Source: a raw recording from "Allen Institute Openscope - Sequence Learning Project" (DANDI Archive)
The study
Head-fixed mice on a running wheel passively watch three 2 s greyscale natural movie clips (A, B, C) while a multi-plane two-photon microscope images four visual cortical areas at two depths each. It asks whether cortical neurons come to predict a learned sequence, and whether such prediction is common to several areas.

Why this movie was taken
It is one of many recordings, not chosen for what it shows, so it may be uneventful. It is an excerpt of a training session (fixed order A-B-C, repeats 157-167 of 500; one earlier training session on record), 16 min in. Awake female mouse 687158, 128 days old, Cux2-CreERT2;Camk2a-tTA;Ai93: GCaMP6f in upper-layer excitatory neurons brightens when a cell fires. Posteromedial visual cortex (PM), 193 µm deep. Left: fluorescence, fixed contrast. Right: same field as dF/F against each pixel's median in this clip, black 0% to white +39%, so steady brightness does not show; flickering speckle is noise. 142 frames, 0-59.32 s, about 0.42 s apart, each averaging 4 raw frames, which blurs fast events. Smoothed; motion-corrected by the authors; no bleaching correction. Pixels 1.21 µm. Clips run back to back: C at 0.8 s, A 2.8, B 4.8, and so on. Recorded running speed is about zero.

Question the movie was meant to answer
Does activity in this PM field change over time, where, and does any change relate to the clips?

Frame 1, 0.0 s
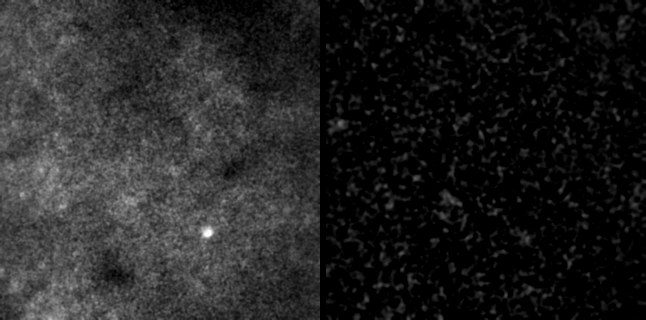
This field holds excitatory neurons of upper cortical layers in PM, a higher visual area that receives input from primary visual cortex, along with their tangled dendrites and axons (neuropil). When a neuron fires, calcium enters through voltage-gated channels and binds GCaMP6f, which brightens quickly and fades over several hundred milliseconds, so each averaged frame reports recent firing rather than single spikes. The mouse is awake and still, seeing A, B and C in fixed order. If its cortex has learned that order, some cells might come to fire in anticipation of a clip, but activity locked to a clip could equally be a plain visual response, and one fixed-order excerpt cannot easily separate the two.

Now, in the last 0.8 s of a B clip, the population looks mostly quiet. Diffuse fluorescence, probably neuropil plus out-of-focus cells, dominates, and few cell bodies stand out. The dark gaps are probably blood vessels, which lack the indicator or shadow the tissue below. One compact, very bright object has no clear matching dF/F signal, so it is near its usual level: perhaps a strongly expressing or calcium-loaded cell. Two weak dF/F patches, at the left edge and left of centre, slightly exceed the speckle and may be modest local activity; one frame cannot establish that.

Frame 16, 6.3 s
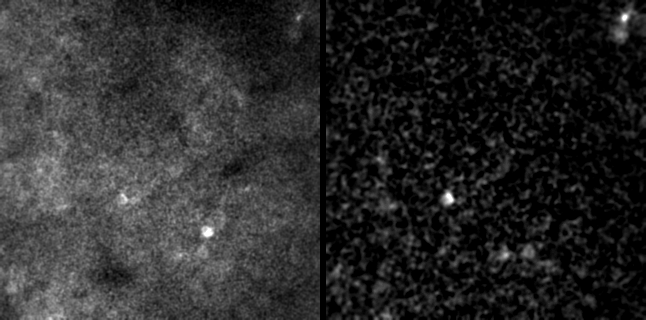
A small subset of PM neurons has now become active while most of the population stays quiet, the sparse firing typical of upper-layer excitatory cells. At 5.5 s, 0.7 s into B, a compact, probably somatic source on the left side jumps about 35% above its median for one frame, probably a short burst. About 1.5 s into B, another source left of centre rises about as far and appears in raw fluorescence. It was faintly raised at 5.0 s and also brightened at 0.4 s, 1.6 s into the previous B, which hints at a repeated late-B response, though two B clips cannot show locking.

The active set changes from moment to moment. Little stands out during C. Late in A, a thin process at the right edge, probably a dendrite or axon, and a diffuse neuropil patch brighten at 4.2 s, and a compact source right of centre at 4.6 s; all have largely faded by 5.0 s. Now a spot and a softer neighbour near the upper right corner, lit since 5.9 s, plus two weaker patches below centre, are active. Visual drive or spontaneous firing could explain these.

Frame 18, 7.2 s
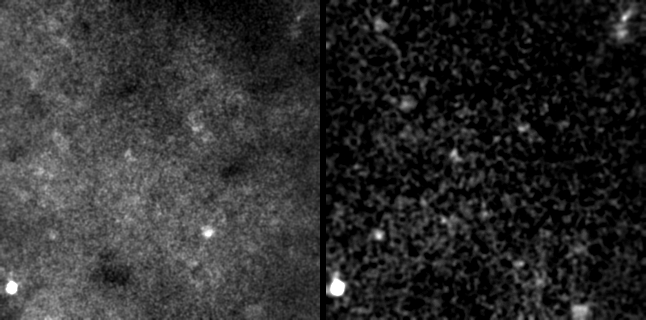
Activity passes between different PM neurons as B gives way to C at 6.8 s. The B-period source left of centre loses most of its signal by 6.7 s, as expected when firing stops, calcium is cleared and GCaMP6f releases it. A compact, probably somatic source right of centre and higher in the field peaks at 6.7 s and leaves only a trace by 7.2 s, so it probably fired one brief burst. Frame averaging cannot place that burst before or after the switch.

About 0.4 s into C, a cell in the lower left corner jumps from near its median to the strongest signal so far, probably a burst of several spikes; a weak spot just above it was already lit at 6.7 s and may be its process or a neighbour. This could be a C-onset response, but the previous C was quiet, so it is not a reliable one, and spontaneous firing remains possible. The upper right pair stays active across the switch, which argues against strict locking there.

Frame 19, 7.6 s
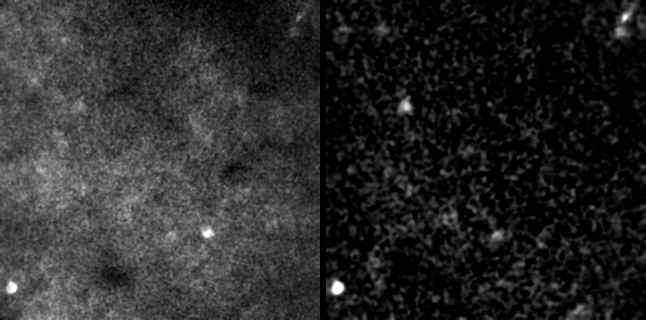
By 0.8 s into C, the lower left neuron stays heavily loaded with calcium after its burst, while other PM sources change places around it. Its dF/F signal is smaller in extent but still at the top of the scale, and the faint extension above it has gone. The cell may have paused or merely slowed its firing, letting some calcium clear; the clipped display hides the true size of the dip.

The compact source up and to the right of that cell, and the small one left of centre, both sink into the speckle within one frame, so each probably had only a little calcium to clear. A probably somatic source in the upper left part of the field, faint at 7.2 s, strengthens and now shows in the raw fluorescence; a weaker patch appears below centre. The upper right pair persists. These staggered time courses argue against one shared C-onset response, but cells tuned to different moments of the clip remain possible.

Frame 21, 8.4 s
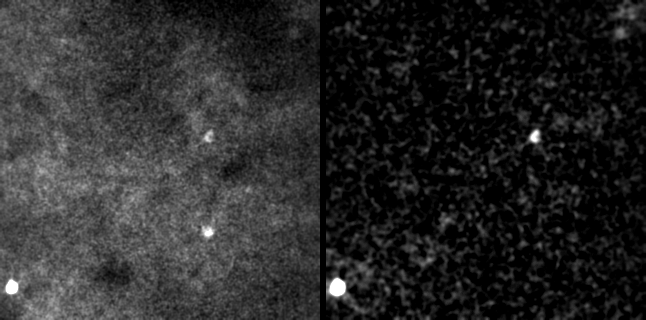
The lower left neuron is still firing. Its dF/F signal, which had shrunk at 7.6 s, enlarges at 8.0 s and is larger still at 8.4 s, so fresh calcium is entering faster than it is cleared, and the dip was probably a short pause between bursts.

Around it, activity keeps changing hands. The upper left source fades over two frames and the upper right pair dims to a trace, consistent with firing stopping and calcium being cleared. Two small sources, one beside the lower left neuron and one left of centre, appear only at 8.0 s, probably after a few spikes each. By 8.4 s, 1.6 s into C, a compact, probably somatic source in the upper half, right of centre, jumps from the speckle to near the top of the scale, also visible in raw fluorescence, suggesting a new burst. It sits where the weaker source rose at 4.6 s, near the end of A, so this is probably the same cell firing late in a second clip.

Such late firing could follow the closing content of each clip, anticipate the next one, or be spontaneous; further repeats are needed to tell.

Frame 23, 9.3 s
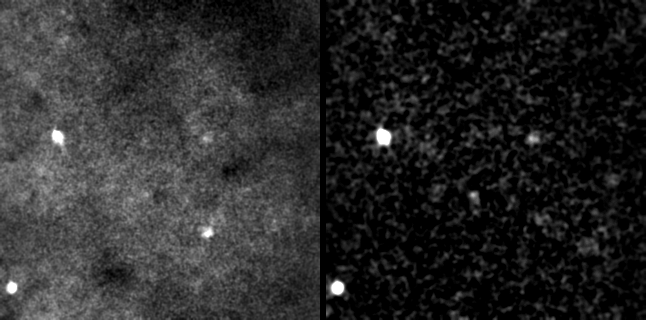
As C gives way to A at 8.8 s, the left-side PM neuron that fired briefly in B at 5.5 s begins a much stronger burst. This probably somatic source is faint and diffuse at 8.8 s, then saturates the dF/F scale by 9.3 s and stands out in raw fluorescence, so many spikes probably loaded it with calcium within about half a second. The timing suits a response to A's opening frames. The averaged 8.8 s frame straddles the switch, but the cell was at its median at 8.4 s, so any anticipatory firing would have to be very late. It did not burst in the previous A, and spontaneous firing remains possible.

Meanwhile the late-C source right of centre holds through 8.8 s, then fades to a weak patch, as calcium clearance after a short burst would give. The lower left neuron shrinks over both frames but stays clipped, so its firing has probably slowed or stopped. The upper right pair is lost in the speckle. A weak small source near centre appears only at 9.3 s and needs confirming.

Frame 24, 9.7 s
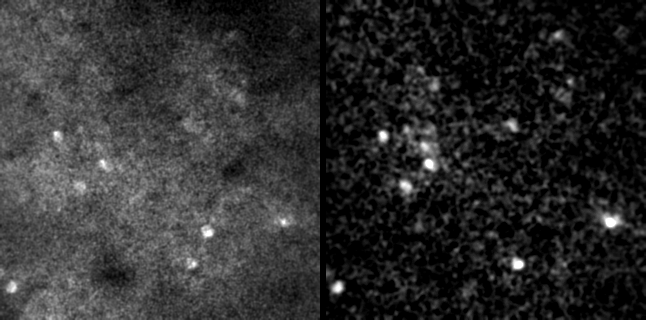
Several PM neurons now fire almost together, about 0.9 s into A, the broadest joint recruitment noted so far. Within one frame, two compact sources left of centre, one below centre and one near the right edge rise out of the speckle to at or near the top of the dF/F scale. All four also show in raw fluorescence, so they are probably cell bodies that each fired a short burst. A diffuse glow above the left-of-centre pair is probably neuropil, suggesting that shared input reached that patch. A feature in A could supply this input, but so could a brief spontaneous or arousal-linked event. No such group was noted in the previous A; a repeat near 15.7 s would favour visual drive.

The neuron that burst at A's onset has already shrunk sharply, so its firing was brief, and the lower left neuron keeps declining. The weak source near centre has gone and remains unconfirmed.

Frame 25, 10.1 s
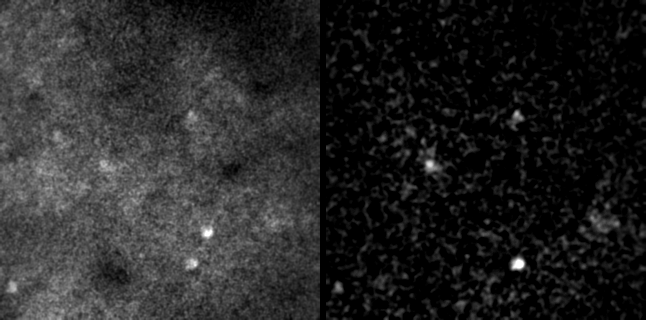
The joint burst early in A was brief, and PM returns towards sparse activity within one frame. About 1.3 s into A, the lower of the two left-of-centre cells drops into the speckle, its partner keeps a smaller signal, and the cell near the right edge leaves only a weak, diffuse patch. Firing in these cells probably stopped soon after 9.7 s, letting calcium clear. The glow above the left-of-centre pair also largely disappears, suggesting that the shared input has ended. A small focus shift could exaggerate so abrupt a fall, but the cell below centre holds its shape and stays saturated, so it probably fired more or had a larger calcium load.

The A-onset neuron is back in the speckle, and the lower left neuron is down to a trace. Right of centre, a weak source appears just above one seen at 9.7 s, probably a neighbouring cell or process. The short duration fits either a passing feature of A or a spontaneous event.

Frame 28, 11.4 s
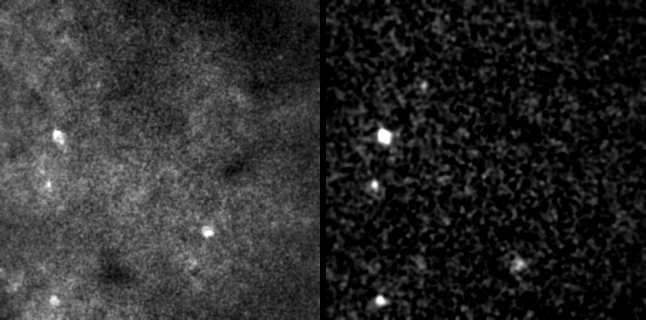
PM falls almost silent late in A, then several neurons fire as B begins at 10.8 s. By 10.5 s nearly every source from the previous frame is lost in the speckle, even the saturated cell below centre, which keeps only about a fifth of its signal, as calcium clearance and GCaMP6f unbinding over 0.4 s could give once firing stops. It reappears weakly at 11.4 s, probably from a few new spikes.

A source on the left side builds gradually, barely above speckle at 10.5 s, clearer at 10.9 s and brightest at 11.4 s. Its faint start before B is compatible with anticipation, but is too close to noise to claim it. About 0.6 s into B, the source above it jumps from the speckle to saturation: this is the same neuron that burst at A's onset, at the same position, and that fired 0.7 s into the previous B. It is therefore not selective for A, and may respond to a feature in each clip. Another source near the bottom left also brightens strongly; both show in raw fluorescence, so they probably fired bursts. Visual drive by B or spontaneous firing could explain them; the next B onset, at 16.8 s, is a test.

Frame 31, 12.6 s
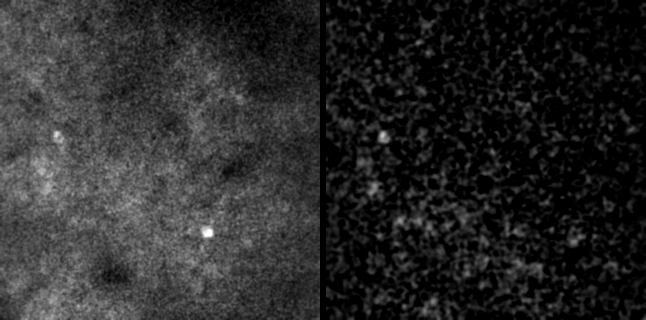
The B-period activity in PM passes through a second small wave, then nearly dies out before B ends at 12.8 s. About 1 s into B, the cell below centre goes from a weak signal to almost 80% above its median and stands out in raw fluorescence, so it has fired a fresh burst. A source left of centre lights up with it for one frame, probably after a few spikes. It lies about 27 µm from the cell that lit late in the previous B, so it is a different one, though a weak source at its own position was raised early in that B.

The left-side neuron that also fires at A's onset stays saturated, then declines over two frames, consistent with calcium clearance after its burst. Its lower neighbour dips and rebrightens at 12.2 s, perhaps from renewed firing. By 12.6 s only modest signals remain in both, and the below-centre cell has fallen to near speckle, alongside a faint diffuse rise across the lower field that is probably weak neuropil activity. The staggered timing argues against one shared B-onset response.

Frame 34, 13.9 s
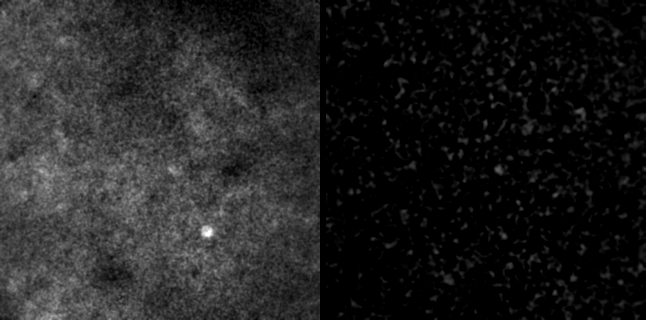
PM stays sparse as C replaces B at 12.8 s: two cells fire briefly, then the field goes almost silent. The left-side neurons lose their last B-period signal by 13.0 s, as calcium clears. A source just left of centre is weakly raised by then and strengthens at 13.5 s, joined by a neighbour near centre. Both show in raw fluorescence, so they are probably cell bodies that each fired a few spikes about 0.7 s into C. By 13.9 s the first has vanished and the second leaves a faint trace.

The lower left neuron, which burst 0.4 s into the previous C, stays silent through 1.1 s of this one. That weakens a reliable C-onset response and favours spontaneous or variable firing.

At 13.9 s fluorescence falls by about 2% across much of the field, most clearly on the left. Fine structure keeps its position and sharpness and the steady bright object barely dims, so a focus shift is less likely than a brief ebb in shared neuropil activity.

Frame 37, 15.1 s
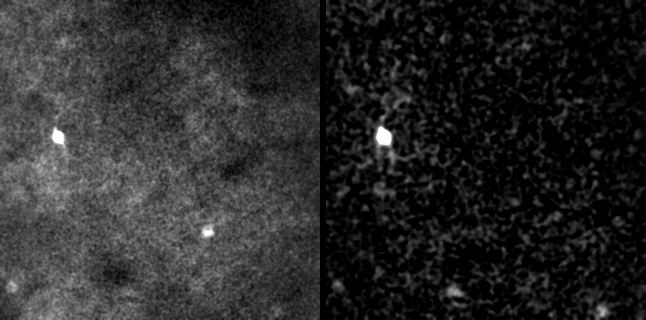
The left-side PM neuron bursts again just after C gives way to A at 14.8 s. This probably somatic source is at its median at 14.7 s, but by 15.1 s it saturates dF/F and is among the brightest objects in raw fluorescence, so many spikes probably loaded it with calcium. Faint strands beside it may be its dendrites or active neuropil. Its position matches that of the previous A-onset burst to within about 2 µm, so this is the same cell, and the repeat supports a response to A's opening. With no visible rise before the switch, visual drive fits better than anticipation, though chance firing remains possible and the cell also fired in B.

Late in C, a cell near the bottom, left of centre, fires from 14.3 s and fades to a weak patch by 15.1 s. The late-C cell of the previous cycle, right of centre, stays quiet. A weak source near the lower right corner appears only at 15.1 s.

The field-wide dip at 13.9 s has largely reversed by 14.3 s, so it lasted only about one frame.

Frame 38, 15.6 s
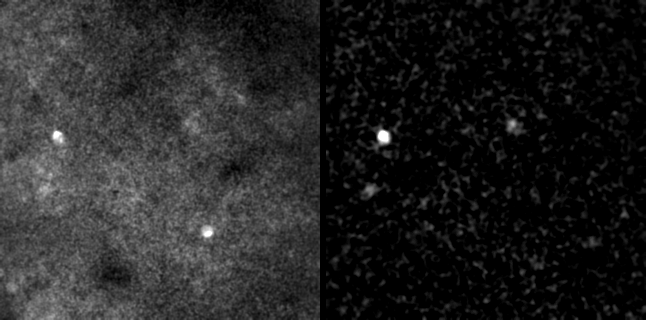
The left-side neuron's burst at A's onset is winding down by 0.8 s into A, and no joint burst follows it. Its dF/F signal is smaller but still clipped, and it has dimmed in raw fluorescence, as expected if firing has slowed or stopped and calcium is being cleared. The faint strands beside it have sunk into the speckle, which fits thin dendrites clearing calcium faster than the cell body, though active neuropil or noise could look the same.

The four cells that fired together at nearly this point in the previous A stay quiet. This weakens the case for a reliable visual response of that group and favours a spontaneous or arousal-linked event, although responses can vary between repeats.

Two weak, softer sources appear instead, one below the bursting neuron and one right of centre. The second lies where a weak source also lit 0.9 s into the previous A, so it may follow that moment of the clip. Both show faintly in raw fluorescence, so a few spikes or local neuropil activity are likely. The weak sources near the bottom and in the lower right corner have gone.

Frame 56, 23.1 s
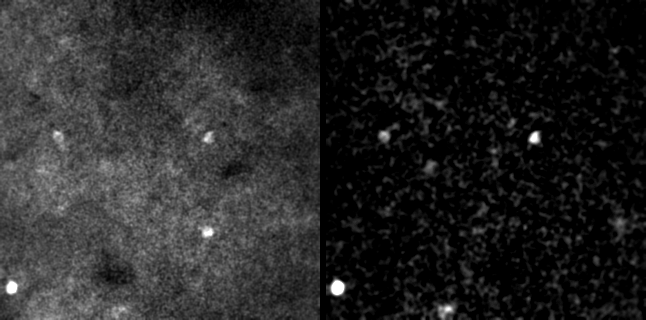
The left-side PM neuron keeps firing through this cycle, and a second neuron begins to mark the ends of clips. The left-side cell falls quiet late in A, then bursts 0.4-0.9 s into B (17.2-17.7 s, about 50% above its median), again at 18.5 s and once in C at 19.8 s, so it responds in all three clips. Its strongest signal still comes at A's onset: it is at its median at 20.6 s and clipped at 21.0 s, 0.2 s into A. It is raised once more by 23.1 s, just into B. The rest of the early B group does not return, so that was no reliable population response.

The right-of-centre cell rises at the end of A (16.4-16.8 s), late in C (20.2-20.6 s) and most strongly at the end of A at 22.7 s, fading into B. Firing before a switch could follow closing frames or anticipate the next clip. A near-bottom cell left of centre fires at 20.6-21.0 s, as it did late in the last C. The lower left neuron fires late in C and bursts from 22.7 s, before B starts, without a clear tie to one clip. A left-of-centre cell of the earlier joint burst saturates 1.1 s into A.

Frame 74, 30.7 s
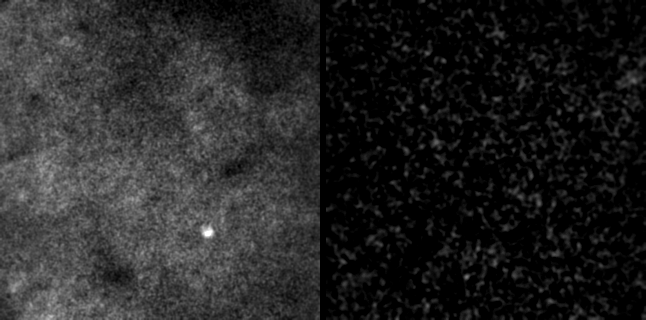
PM goes through another round of sparse firing, then falls nearly silent by the end of B. The left-side neuron is raised about 0.8 s into B (23.6 s), and an elongated source near centre lights for two frames. The lower left neuron fades to a trace at 24.4 s, so firing stopped and calcium cleared within about 1.3 s. Another left-side source, probably somatic, is active only at 24.4 s.

The lower left neuron then climbs through C, from 0.4 s to 1.7 s, and decays into A: a long, fresh bout of firing. C activity in several cycles suggests a possible bias, but its timing varies and it also fired late in A and into B.

The left-side neuron brightens strongly at 26.9-27.3 s, with a faint extension that may be a dendrite. It was at its median at 26.5 s, so its firing began at or just after the switch to A. It is weakly active again at 29.4 s, 0.6 s into B.

The right-of-centre cell fires late in C (26.5 s) and again across the A-B switch (28.6-29.0 s), so its end-of-clip firing repeats. A diffuse lower-right patch at 28.2 s is probably neuropil. No strong B group appears.

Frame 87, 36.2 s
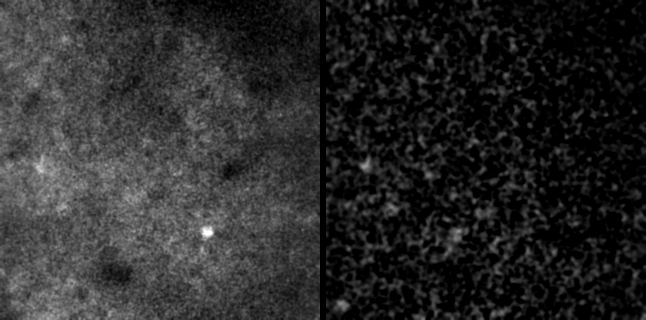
PM returns to sparse firing after the lull, through brief bursts in separate cells. The lower left neuron is weakly raised just after C begins and at 32.4 s, late in the clip, probably after a few spikes. It has now been active in four of six C clips, which keeps a C bias possible.

The left-side neuron bursts again at A's onset: near its median at 32.4 s, it saturates by 33.2 s, 0.4 s into A, and has gone by 34.1 s. The position is unchanged, so one cell has now fired at the start of five of six A clips.

The right-of-centre cell rises at 34.5 s, 1.7 s into A, peaks about 70% above its median at the switch and fades in B. This is its fifth end of A in six, so it too has a clip relation; its start before B suits late-A content or anticipation. An upper-left-corner source saturates at 34.5 s, and dims by 34.9 s and is lost at 35.3 s, as calcium clears.

By 36.2 s dF/F rises weakly and diffusely, probably from neuropil activity, and a weak source near the lower left corner is a neighbour of the lower left neuron, not that cell.

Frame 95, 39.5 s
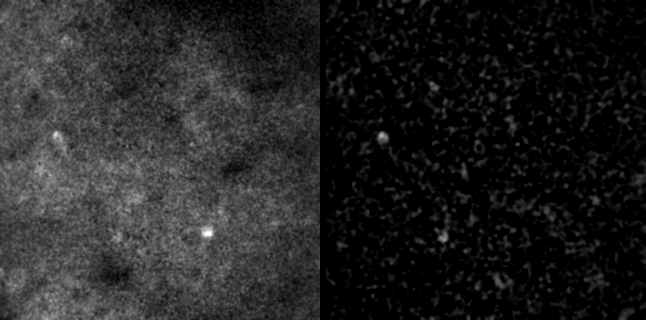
The left-side PM neuron bursts again as A begins at 38.8 s, after a nearly silent C. It is lost in the speckle through 38.7 s, about 0.1 s before the switch, but 0.3 s into A it saturates dF/F and stands out in raw fluorescence, with a faint strand below it that is probably a dendrite. By 39.5 s its signal is much smaller, so firing has probably stopped and calcium is being cleared. The same cell has now fired within about half a second of A's start in six of seven A clips, the strongest clip relation so far. The quiet frame just before the switch gives no sign of anticipation and favours a visual response.

A probably somatic source in the lower half, left of centre, fires and fades alongside it, so some drive may be shared.

The lower left neuron stays quiet in C, which weakens its C bias. A source right of centre, beside the end-of-A cell, is weakly raised at the end of B (36.6 s), where it also fired at 6.7 s. The diffuse rise at 36.2 s is largely gone by 36.6 s.

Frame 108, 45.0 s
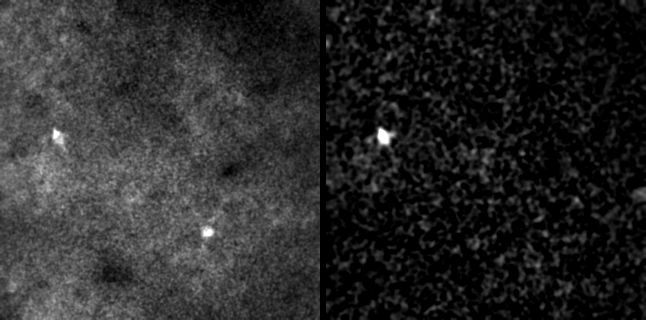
The same left-side PM neuron bursts again as A begins at 44.9 s. Lost in the speckle at 44.6 s, it saturates dF/F by 45.0 s with a faint extension, probably a dendrite, in raw fluorescence. It has now marked seven of eight A clips at one fixed position. A strong signal in the first frame after the switch requires spikes very soon after it, but that frame averages about 0.4 s, and the cell was at its median in the frame before, so a rapid visual response fits and a ramp before A does not.

Other activity is scattered but partly repeated. Late in A a diffuse left-of-centre patch, probably neuropil, brightens near a cell of the first joint burst. The right-of-centre cell rises again at the A-B switch (40.8 s), together with the lower left neuron. A thin upper-right process, probably a dendrite or axon, strengthens during B. Beside the end-of-A cell, a neighbour fires from 42.5 s, late in B, into the start of C, as it did at 6.7 s. Further right and lower, a compact, probably somatic source saturates 0.5 s into C and is gone by 44.2 s, suggesting a short burst.

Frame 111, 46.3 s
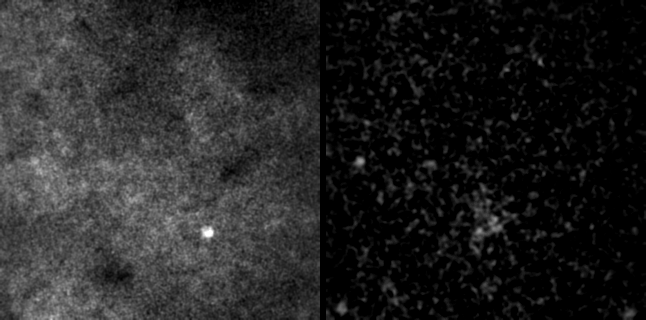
The left-side neuron's burst at A's onset ends within the first second of the clip, while small sources elsewhere fire in turn. It is smaller but still clipped 0.5 s into A, falls to a trace at 1.0 s and is lost by 1.4 s, so firing probably stopped early and calcium was cleared. The same brief course followed its burst in the previous A, which fits one cell driven by a short passage at A's start.

An upper-left source and one in the lower right corner rise together at 45.4 s, both visible in raw fluorescence; the first is gone by 45.9 s, when a separate source near the top edge takes over for one frame. A lower-left-corner source also appears then and weakens by 46.3 s. It lies about 22 µm from the lower left neuron, where a weak source rose at 36.2 s, so it is a neighbour, and the lower left neuron itself stays quiet.

By 46.3 s a diffuse patch below centre brightens, probably neuropil receiving local input, and a weak source appears near the left edge.

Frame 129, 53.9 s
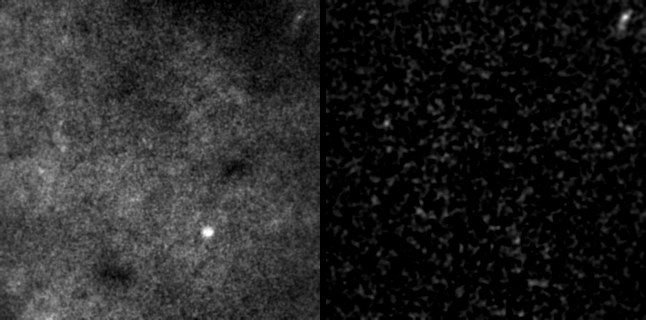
The left-side neuron fires at A's onset once more, now in eight of nine A clips. It is at its median at 50.5 s, faint in the frame that straddles the switch, saturates dF/F 0.4 s into A (51.3 s) and has almost gone by 51.7 s. Its position matches its earlier bursts, so this is the same cell, and the quiet frame before the switch again gives no sign of anticipation. It is weakly raised 0.5 s into B (53.4 s), an echo of its stronger early B firing.

Elsewhere, a few scattered central sources flicker on about 0.7 s into B, and the field is nearly silent through C. A bottom-edge source, left of centre, saturates with the A burst and then vanishes, and the lower-half source that accompanied the 39.1 s burst fires at 51.7 s. The right-of-centre cell leaves only traces at the two A-B switches.

An elongated upper-right source, probably a dendrite or axon, lights up 1.3 s into A and strengthens in B. It was active in two earlier B clips, but this start well before the switch shows that B's images are not needed to begin it.

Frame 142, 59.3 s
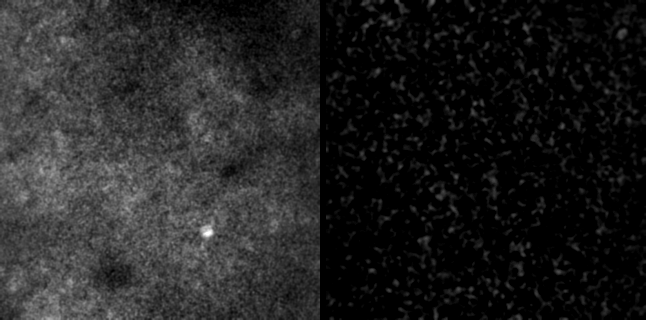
PM ends the excerpt with sparse, brief firing in cells that have fired at these clip times before. The left-side neuron answers the last A too: quiet at 56.8 s, it rises to about a third above its median 0.3 s into A (57.2 s), at its usual position, and is lost by 57.6 s. It has therefore fired at the start of nine of ten A clips, missing only the first, and never visibly before the switch.

The near-bottom cell left of centre fires from 56.4 s, saturates late in C and weakens in A, consistent with calcium clearance. The same cell did this at 14.3 and 20.6 s, so late C may drive it, though not reliably. One source right of centre fires late in B (54.7 s), as at 6.7 and 42.5 s. The right-of-centre end-of-A cell rises at 58.5 s with a neighbour just above it, perhaps through shared input, and is brightest at 58.9 s, at the switch to B.

All these are lost by 59.3 s. The upper-right process persists to 54.3 s in B, fades in C and is faint during A, so its B preference is loose.

